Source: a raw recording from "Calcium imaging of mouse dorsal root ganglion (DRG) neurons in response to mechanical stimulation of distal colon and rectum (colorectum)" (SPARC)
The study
The authors remove the mouse colorectum with its spinal nerves and DRGs still attached, stimulate the colorectum mechanically and then chemically, and image DRG neurons to find which respond and in which ganglia they lie.

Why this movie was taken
It is one of many recordings made to survey responses ganglion by ganglion, not chosen for what it shows. It films the L1 DRG of mouse 20200123 (female, 16.7 weeks, saline group), live ex vivo, widefield. VGLUT2 sensory neurons express GCaMP6f (brighter when calcium rises). The stimulus, read from the file name, is probably graded colorectal distension (steps from 15 to 60 mmHg); onset times are not recorded. "lyr2" may mean a second focal layer; this is not stated. Top: fluorescence, reduced in size. Bottom: the same field aligned, showing each spot's rise over baseline relative to its surroundings (black none, white 4%), lightly smoothed in space and time; it hides field-wide changes, and movement, focus shifts, debris or dust can light it up. 175 frames, 0 to 34.8 s, about 0.2 s apart (one in 12 of 2100 kept), so brief events can be missed. The record's frame rate and pixel size do not fit this file; scale unknown.

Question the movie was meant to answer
Do any neurons in this ganglion change their calcium signal during the recording, and if so, which, when and for how long?

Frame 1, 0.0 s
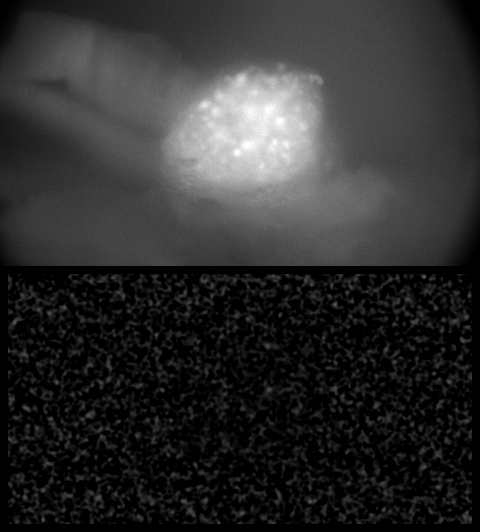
The L1 dorsal root ganglion holds the cell bodies of sensory neurons whose single axon splits, one branch running to peripheral tissue and the other into the spinal cord. In mice, colorectal afferents reach the thoracolumbar ganglia, including L1, through the lumbar splanchnic nerves, but they are a small minority among neurons serving skin, muscle and other viscera. Stretch of the gut wall opens mechanosensitive channels in their endings. The resulting spikes travel along the axon and can invade the soma, where voltage-gated channels admit calcium and GCaMP6f brightens. The experiment asks which somata do this, probably as distension pressure steps upward.

At this moment the ganglion appears to be at rest. Many round somata stand out against a diffuse glow from out-of-focus neighbours, while the paler band joining the ganglion is probably its nerve or root. Brighter somata need not be active, since resting brightness also depends on how much GCaMP6f a cell expresses, its basal calcium and its depth. The rise-over-baseline map supports quiet: it carries only faint mottling, as strong outside the ganglion as within it, so this is noise rather than calcium, and no soma stands out as responding. Whether distension has begun cannot be told.

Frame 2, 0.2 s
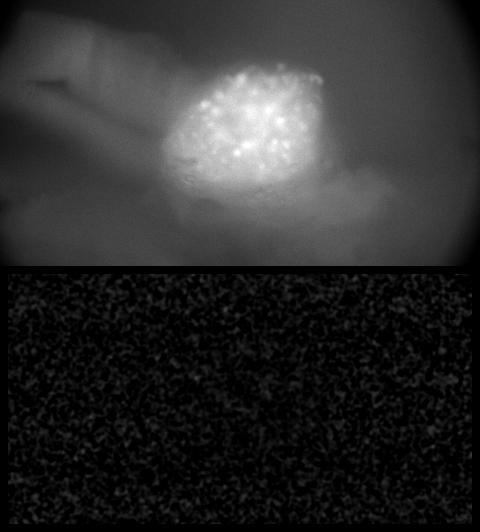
The ganglion's neurons stay at rest: no soma raises its calcium detectably over this 0.2 s. The faint mottling in the rise-over-baseline map has rearranged rather than persisted, and its few slightly brighter specks are no stronger over the ganglion than over the cell-free surroundings. A responding neuron should instead hold its signal at one soma over successive frames, because in other neurons GCaMP6f brightens within roughly a tenth of a second of a spike burst but takes several tenths or longer to fade, as calcium is pumped out and released from the indicator. The same somata keep the same relative brightness, which supports a steady basal calcium.

This quiet does not prove that every axon is silent. A lone spike may admit too little calcium to rise above the noise, and deeper cells are blurred into the glow. Either distension has not begun, or no visible neuron has responded to it yet.

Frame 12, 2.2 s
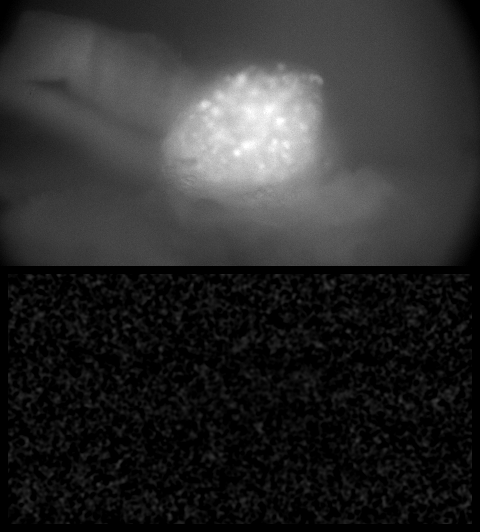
The ganglion's neurons remain at rest for these two seconds, with no soma building up and holding a calcium rise. A faint speck near the ganglion's edge lasts only a few tenths of a second, and an equally strong one appears over cell-free background at the same time, so neither counts as a response; smoothing in time can carry noise across neighbouring frames.

The longer quiet says more than the first 0.2 s did. If a distended colorectum were driving sustained firing in one of these somata, calcium would enter with each spike faster than pumps cleared it, and GCaMP6f should climb and stay bright across several frames. That makes strong, ongoing firing unlikely in the in-focus cells, though sparse spikes or spikes that fail to invade the soma would be missed. Probably either the gut is not yet distended enough, or the visible neurons serve other targets.

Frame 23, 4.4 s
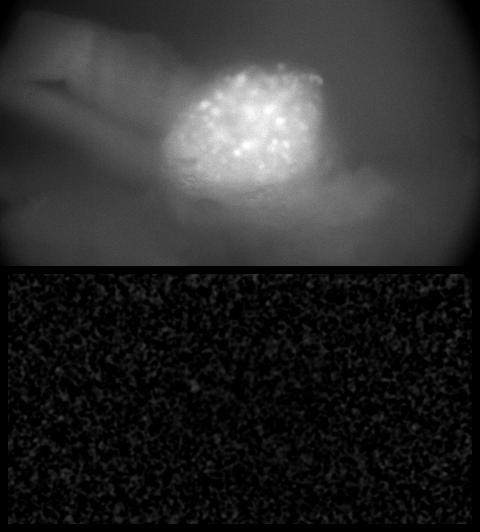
One neuron near the edge of the ganglion facing the pale nerve or root may be admitting a little calcium, while the other visible somata stay quiet. Until about 3.6 s the rise-over-baseline map holds only shifting mottling. At 4.0 s a faint patch appears just inside that edge; it peaks near 4.2 s at roughly 1% over baseline and is already slightly weaker at 4.4 s. Unlike the earlier specks, it keeps its place and stands well clear of that soma's own earlier fluctuations, as expected if one or a few spikes are loading it with calcium.

This is a candidate, still small beside the noise of the map, and smoothing in time links neighbouring frames. A tissue shift is a less likely source, because the ganglion hardly moves before 4.4 s. If the neuron is firing, its true rise is probably larger, because out-of-focus glow dilutes it. In intact ganglia imaged much faster than this, single spikes gave visible GCaMP6f transients [PMC6513768], so even a brief, weak rise could be real firing.

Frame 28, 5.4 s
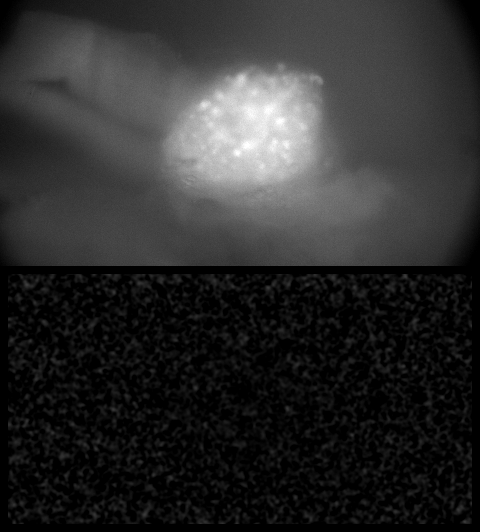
The neuron facing the pale nerve or root lets its small calcium load fade, and no visible soma sustains a rise over this second. Its signal declines from about 4.2 s and is gone by about 5.0 s, a fall over several tenths of a second that fits calcium clearance after one or a few spikes. A weak speck reappears at the same soma at 5.4 s, still too faint to count as renewed firing.

The ganglion itself shifts at about 5.0 s, by roughly a hundredth of a soma width, and stays displaced. Colorectal distension in this dataset tugs the ganglion in steps: another distension recording of this same ganglion shows such shifts at its own times. A pressure step has therefore probably begun, although pressure itself is not recorded. The neuron's small rise came before it. A second faint patch, at another margin among the small bright somata at 4.6 to 4.8 s, nearly gone by 5.0 s, falls around this shift, so tissue movement explains it better than calcium does.

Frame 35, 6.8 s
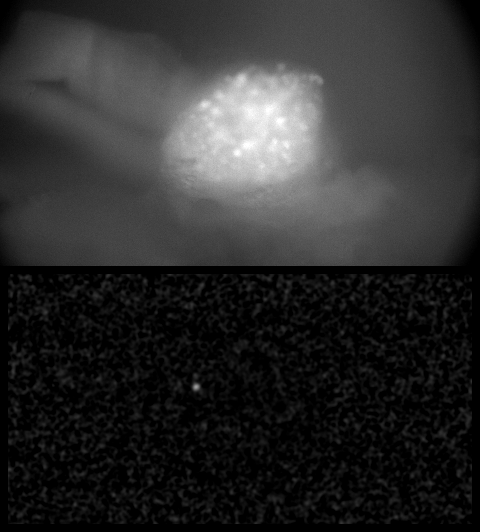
One neuron just inside the ganglion edge facing the pale nerve or root now loads calcium, the first convincing response here. Its GCaMP6f signal emerges at 5.4 to 5.6 s, climbs until about 6.0 s, stays high through 6.6 s and is slightly weaker at 6.8 s, still about 2 to 3% over baseline and well above the mottling. A climb over several tenths of a second followed by a plateau suggests a short spike train, with calcium entry roughly balancing clearance, rather than one spike. The signal stays compact and fixed, at the soma that brightened weakly at 4.2 s, while neighbouring bright somata and edges remain dark, which argues against tissue movement.

The climb begins about half a second after the ganglion shifted at 5.0 s, and the ganglion is still displaced. Distension may therefore be driving this neuron, but the weak rise at the same soma came before the shift, so spontaneous firing that happens to fall within the step remains possible. A faint patch beside it is too weak to count as a second cell.

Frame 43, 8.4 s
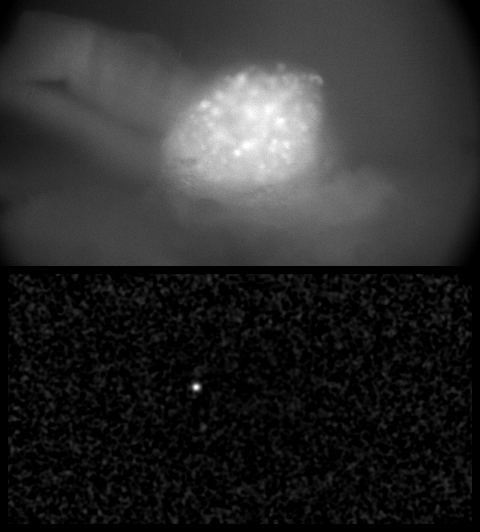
The neuron facing the pale nerve or root fires again before its first calcium load has cleared, so its response now looks like repeated bursts rather than one short train. Its GCaMP6f signal sinks slowly from 6.8 to about 7.6 s, as expected when firing slackens and pumps outpace entry. It then climbs steeply between 7.8 and 8.2 s and is near the map's 4% ceiling at 8.4 s. New calcium probably adds to what remained, and the stronger rise suggests more or faster spikes. The ganglion keeps the same displaced position throughout, so a new pressure step at the second climb is unlikely; irregular bursting under steady pressure, or unrelated to it, fits better.

A second soma along the same side of the ganglion probably fires too: a compact patch, as wide as the first neuron's, stands out at 7.0 to 7.4 s at just over 1%, then fades to a faint trace. A patch flares at this same spot in two other recordings of this ganglion, which makes a real cell much likelier than movement. The weak patch beside the first neuron is lost as that cell peaks, so it does not simply mirror that cell's calcium, but it is too faint to call another neuron.

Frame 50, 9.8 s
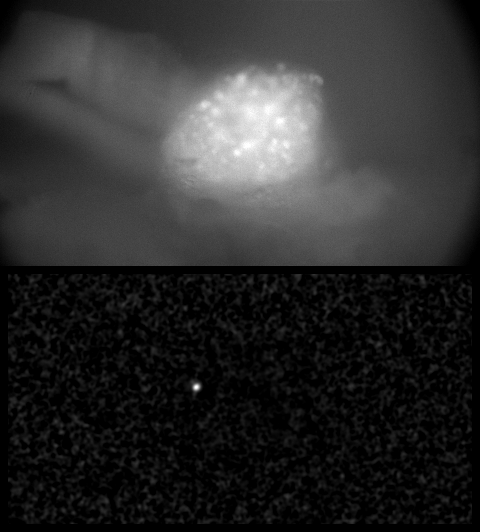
The neuron facing the pale nerve or root keeps a high calcium load for the whole 1.4 s, so it is probably still firing. After its first burst, GCaMP6f sank visibly within a second; now the signal holds at about 4% over baseline without a hidden decline, as expected if spikes keep replacing the calcium that pumps remove. The ganglion stays displaced until about 9.6 s and then moves back by 9.8 s, which probably marks the end of the first pressure step. Up to then a mechanosensitive afferent under held distension could fire this way, but so could a spontaneously active cell.

The second soma, farther along the same side, loads calcium again: its patch strengthens at 8.6 to 8.8 s and is almost gone by 9.2 s. Its compact return at the same place, while the ganglion is not shifting, makes noise or movement unlikely and suggests a few spikes rather than sustained firing, although dark debris lies close by. No other soma in view responds, which argues against a general excitation of the ganglion.

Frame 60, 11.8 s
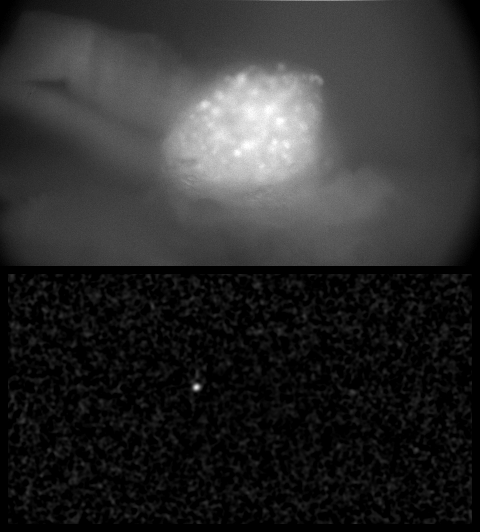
The neuron facing the pale nerve or root still carries a high calcium load, now for more than three seconds since its second climb, so it is probably still spiking. Its GCaMP6f signal dips only slightly around 10.2 to 10.4 s, is back near the ceiling by 10.8 s, and at 11.8 s sits a little below its 9.8 s level. The absence of the steady decline seen after the first burst suggests that entry keeps nearly matching clearance.

The ganglion meanwhile rests near its starting position from 9.8 s and shifts again at about 11.4 s, probably the gap after the first pressure step and the start of the second. The neuron's calcium holds high across that gap instead of falling, and no clear climb follows the new shift. Firing that outlasts the step does not fit an afferent simply tracking pressure; an afterdischarge or ongoing spontaneous firing fits better.

The second soma along the same side shows no clear new rise. At 11.2 s a weak, diffuse patch on a different margin, among the small bright somata, is gone by 11.4 s; it falls at the shift, so tissue movement is the likelier cause.

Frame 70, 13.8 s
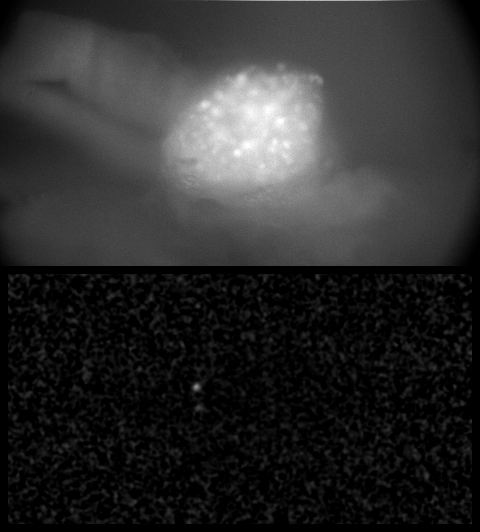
The neuron facing the pale nerve or root is now clearing calcium faster than it enters, so its firing has probably slowed or stopped. Its GCaMP6f signal dips slightly by 12.0 to 12.4 s and returns near the map's ceiling at 12.8 s, suggesting one more burst. It then falls to roughly half that level by 13.8 s, a half-time of just under a second, which fits calcium being pumped out while the indicator releases it. About five seconds of high calcium thus seem to be ending. The ganglion stays displaced during the fall, so a drop in pressure is an unlikely cause; adaptation to held distension or the end of a spontaneous bout fits better.

As this cell dims, a compact patch a few soma widths away along the same edge emerges from a trace at 13.4 s to about 1% at 13.8 s. It lies between the first neuron and the second soma that fired earlier, so it is neither of them. Its opposite course suggests a third neuron beginning to fire, but at this strength it remains a candidate until it persists.

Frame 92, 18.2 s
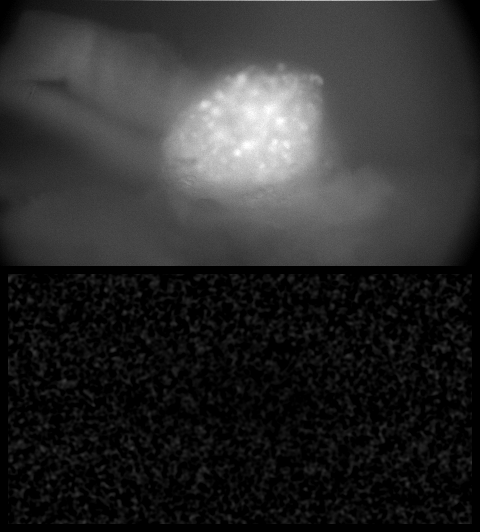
The neuron facing the pale nerve or root clears its calcium, so its firing has very probably stopped. Its GCaMP6f signal is somewhat weaker at 14.6 s, only a faint spot at 15.2 s, and then a trace that lingers past 16.0 s and reaches baseline by about 17.5 s. The fall pauses around 14.0 to 14.4 s, perhaps from a few late spikes. Its detectable load thus lasted about twelve seconds, although the strong part ended by 13 s.

The ganglion stays displaced until about 16.0 s, returns, and shifts again at 17.8 s, probably the end of the second pressure step and the start of the third. The neuron's decline began some three seconds before the return, so falling pressure did not cause it, and no new climb accompanies the third shift by 18.2 s.

The neighbouring candidate holds a weak, unsteady signal: about 1% at 15.2 s, a trace at 16.0 s, brighter at 16.2 to 16.8 s, gone by 18.2 s. Its return after the first neuron dims makes a separate, sparsely firing neuron possible. Yet its later patch is broader than the active somata and brightens as the ganglion moves back, so tissue movement or a deeper cell remains possible.

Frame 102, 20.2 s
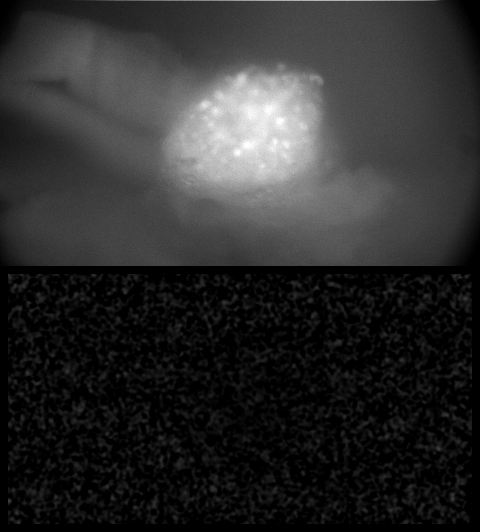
A soma inside the ganglion, set in from its margin and apparently away from the edge facing the pale nerve or root, probably takes up calcium briefly. The map shows nothing there at 18.8 s; a patch appears at 19.2 s, is strongest at about 19.4 s at roughly 1% over baseline, weakens by 19.8 s and is lost in the mottling at 20.2 s. A quick rise followed by a fade within about a second would fit one or a few spikes, with too little calcium entering to sustain GCaMP6f. The patch holds its place while the ganglion keeps a steady displaced position, so tissue movement is unlikely, but it is broader than the active somata near the edge, as an out-of-focus cell would be, and a single weak episode is only a candidate.

The first neuron stays at baseline, and its neighbouring candidate does not return. The third, probably stronger, pressure step has now lasted over two seconds without renewed firing in the first neuron, which weakens distension as its simple drive.

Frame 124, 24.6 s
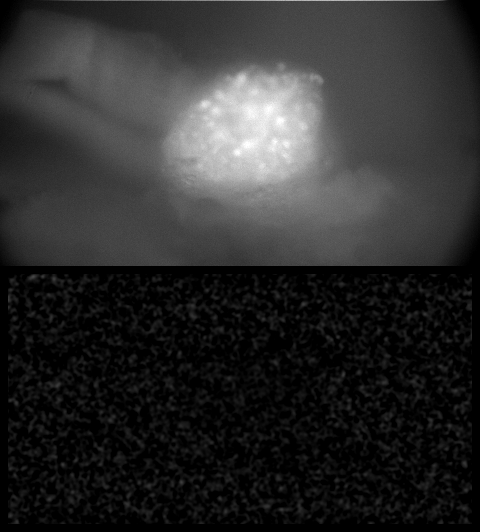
The ganglion's neurons are quiet again although the tissue is still being pulled in steps: no soma shows a calcium rise that stands out and persists between 20.2 and 24.6 s. The ganglion stays displaced until about 22.4 s, moves back by 23 s, and from 24.2 to 24.4 s makes its largest shift yet, about a twentieth of a soma width. These are probably the end of the third pressure step and the start of the fourth and strongest. A brief patch at the margin among the small bright somata at 24.0 to 24.2 s coincides with that shift, as earlier flickers there did, and is probably movement.

The neuron facing the pale nerve or root has now stayed at baseline for about seven seconds since its calcium cleared. Its silence through most of the third step, and so far in the fourth, means it does not track pressure in a graded way. Adaptation or desensitisation after the earlier firing could explain this, as could a spontaneous bout unrelated to pressure. Neither its flickering neighbour nor the interior soma fires detectably again. Isolated spikes could still be missed.

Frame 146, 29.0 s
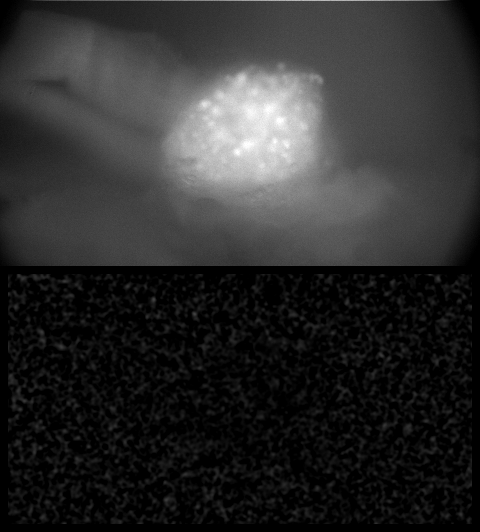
The ganglion's neurons stay at rest from 24.6 to 29.0 s: no soma gains a calcium signal that outlasts the shifting mottling. That mottling is, if anything, fainter over the bright ganglion than around it, so another load like the first neuron's 2 to 4% rise would have stood out, although single spikes or very brief firing could still be missed.

The ganglion holds its largest displacement for this whole interval, so the fourth pressure step, probably the highest, is still being applied. The neuron facing the pale nerve or root stays dark throughout and has been quiet for more than 11 seconds. A non-desensitised stretch-sensitive colorectal afferent that fired at a lower step would be expected to fire at least as strongly now. Its silence therefore counts against its earlier bout being a simple response to pressure, and favours either spontaneous firing or loss of sensitivity after the first steps. The weaker candidates gain no further support.

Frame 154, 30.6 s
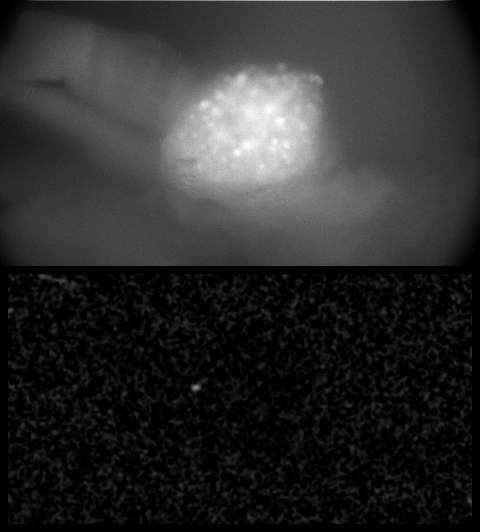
A neuron just inside the ganglion edge facing the pale nerve or root starts loading calcium again, the same soma that fired from about 5.5 s, after more than 12 seconds of quiet. Its GCaMP6f signal is absent at 30.0 s, reaches about 1% at 30.4 s and roughly 2% at 30.6 s, a steep, compact rise that suggests a new burst of spikes. No other soma brightens, so this is not a general excitation.

The ganglion springs back toward its resting position at about 29.2 s, probably as the fourth pressure step is released, and shows no new step as the neuron starts firing about a second later. The cell is thus excitable, yet stayed silent through the strongest pull. It may fire spontaneously, or respond to deflation or a gut contraction that follows it. In another distension recording of this ganglion the same soma was already bright before the first shift and flared both within and between steps, which favours spontaneous bursting.

A faint streak also strengthens along the outer border of the pale nerve or root. Its linear shape suggests slight tissue movement there, which would not by itself produce one compact soma signal.

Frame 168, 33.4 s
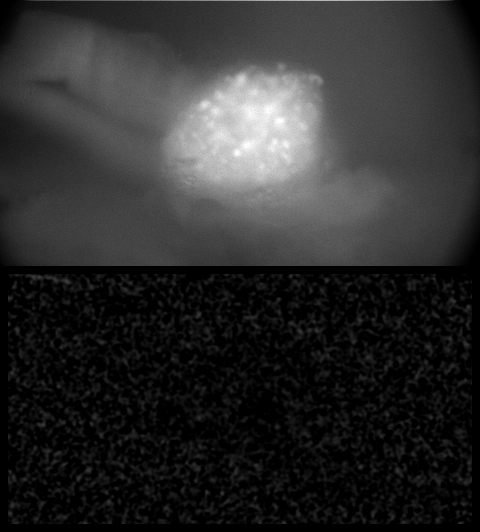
The neuron facing the pale nerve or root fires only a short burst this time and then clears its calcium. Its GCaMP6f signal peaks near 31.0 s at roughly 2 to 3% over baseline, is clearly weaker by 31.6 s and falls to a faint spot at 32.0 s, halving in just under a second, as it did after the first bout. The fall then stalls, with a slight rise at 32.4 to 32.8 s that suggests a few late spikes, and the trace sinks into the mottling by 33.4 s. The streak along the nerve border comes and goes on a different schedule, which further argues against movement as the source of the soma signal.

At about three seconds, this bout is shorter and weaker than the first. The ganglion stays near its resting position throughout, so no held pressure step accompanies it, and spontaneous firing or a brief pressure change, perhaps a gut contraction after deflation, is the likelier cause. No other soma joins in.

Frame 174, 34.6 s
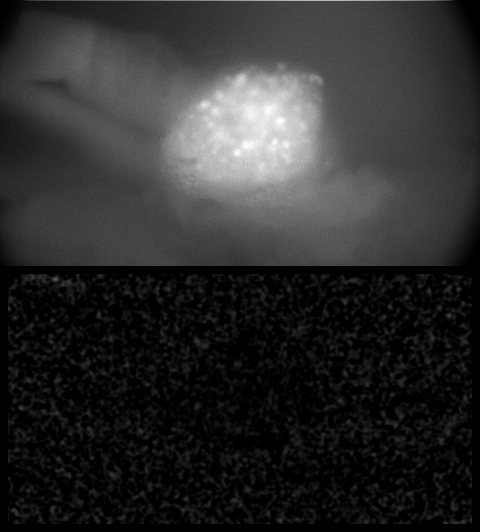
The ganglion's neurons end the recording at rest: from 33.4 to 34.6 s no soma gains a calcium signal above the shifting mottling. The neuron facing the pale nerve or root stays close to baseline, so its second bout is over. The streak along the nerve's outer border strengthens again by 34.2 s while this soma stays dark, further evidence that movement there does not produce the soma's signal.

Over the whole movie, one neuron responds convincingly, with a long bout from about 5.5 s whose calcium cleared by about 17.5 s, and a weaker one of about three seconds from 30.4 s. A second soma along the same side probably fired twice, at 7.0 to 7.4 s and 8.6 to 8.8 s. The patch between them and one interior soma remain candidates. Sparse activity fits colorectal afferents being a small minority in L1, but the main neuron's firing does not follow the ganglion's four step-like shifts: it outlasted the first, stopped during the second, was absent in the last two and returned after release. That favours spontaneous firing, although the missing pressure record leaves this inference indirect.

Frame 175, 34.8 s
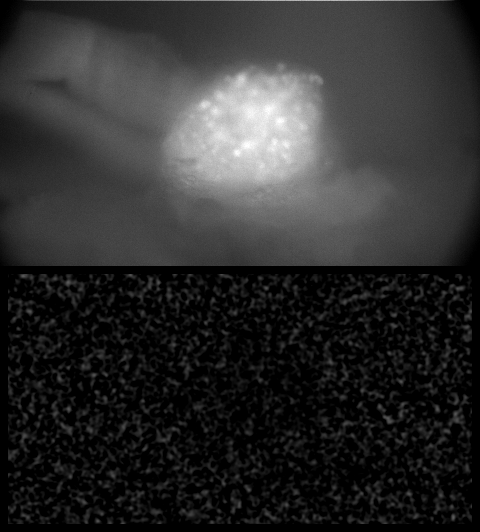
The ganglion's neurons stay at rest in this last 0.2 s: no soma gains a compact calcium signal, and the neuron facing the pale nerve or root remains close to baseline. The mottling in the rise-over-baseline map is slightly stronger, but it strengthens over cell-free surroundings too and remains weakest over the bright ganglion. It is therefore noise, probably because smoothing in time has fewer frames to average at the end of the recording, and not weak excitation of many neurons.

The active neuron's second bout thus ends within the recording, followed by only about a second and a half of quiet. That is far shorter than the nearly 13 seconds between its two bouts, so this silence cannot show whether it had stopped firing for good or would have fired again.

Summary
Sensory somata in the L1 ganglion report spikes arriving from their peripheral axons. Spikes that invade the soma open voltage-gated channels, calcium enters and GCaMP6f brightens; pumps and internal stores then clear the calcium. Most visible neurons stayed at rest throughout.

One neuron just inside the edge facing the pale nerve or root rose weakly near 4.2 s, then loaded calcium from about 5.5 s. It partly cleared by 7.6 s, climbed steeply to about 4% over baseline by 8.4 s and stayed high, with small dips, until about 13 s, probably because repeated spikes replaced the calcium being removed. The signal halved by 13.8 s and reached baseline by about 17.5 s. After more than 12 s of quiet the same neuron fired more weakly from 30.4 s, peaked near 31.0 s and was close to baseline by 33.4 s.

The ganglion itself shifts slightly in four plateaus, at about 5.0 to 9.7, 11.4 to 16.1, 17.8 to 22.5 and 24.3 to 29.1 s, the last the largest. They are probably the four distension steps: 5 s steps from 15 to 60 mmHg were used in a similar preparation [PMC6513768], another distension recording of this ganglion shows the same pattern, and a shear recording does not.

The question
Yes: one neuron convincingly changes its calcium, from about 5.5 to 17.5 s (strongly until 13 s) and from 30.4 to 33.4 s. The 13.8 s frame shows it clearing the first load; it is dark at 29.0 and 34.8 s. A second soma along the same side probably fires briefly at 7.0 to 7.4 and 8.6 to 8.8 s. Candidates are a patch between these two, from 13.4 to about 17.4 s, and an interior soma at 19.2 to 19.8 s. Flickers at another margin at 4.8, 11.2 and 24.2 s coincide with the shifts and are probably movement. The movie answers clearly for one neuron, but not for weak or deep cells, single spikes or changes shared by the whole ganglion. It does not show that colorectal distension caused the firing.

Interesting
1. The main neuron does not follow the probable pressure steps. It begins about half a second into the first, outlasts it, stops during the second, is silent in the last two and fires about a second after release. In the other distension recording it is bright before the first step. Spontaneous bursting fits best; desensitisation, deflation or gut contraction remain possible. The mismatch is fairly certain if the shifts mark pressure, its cause unknown. Synchronised pressure recording, repeated distensions and cutting the colorectal nerve supply would separate these.

2. The second soma flares briefly at the same spot in this movie and in two others, under distension and shear. This suggests a real neuron firing sparsely without a clear tie to either stimulus; nearby debris leaves some doubt. Confidence is moderate. Long recordings without stimulation would show its resting rate.

3. The main neuron's calcium halves in just under a second after both bouts, then the fall stalls. Late spikes could cause the stall, as could calcium released slowly from mitochondria. Confidence is low. Soma recording with imposed spike trains, with and without blocking mitochondrial uptake, would test it.

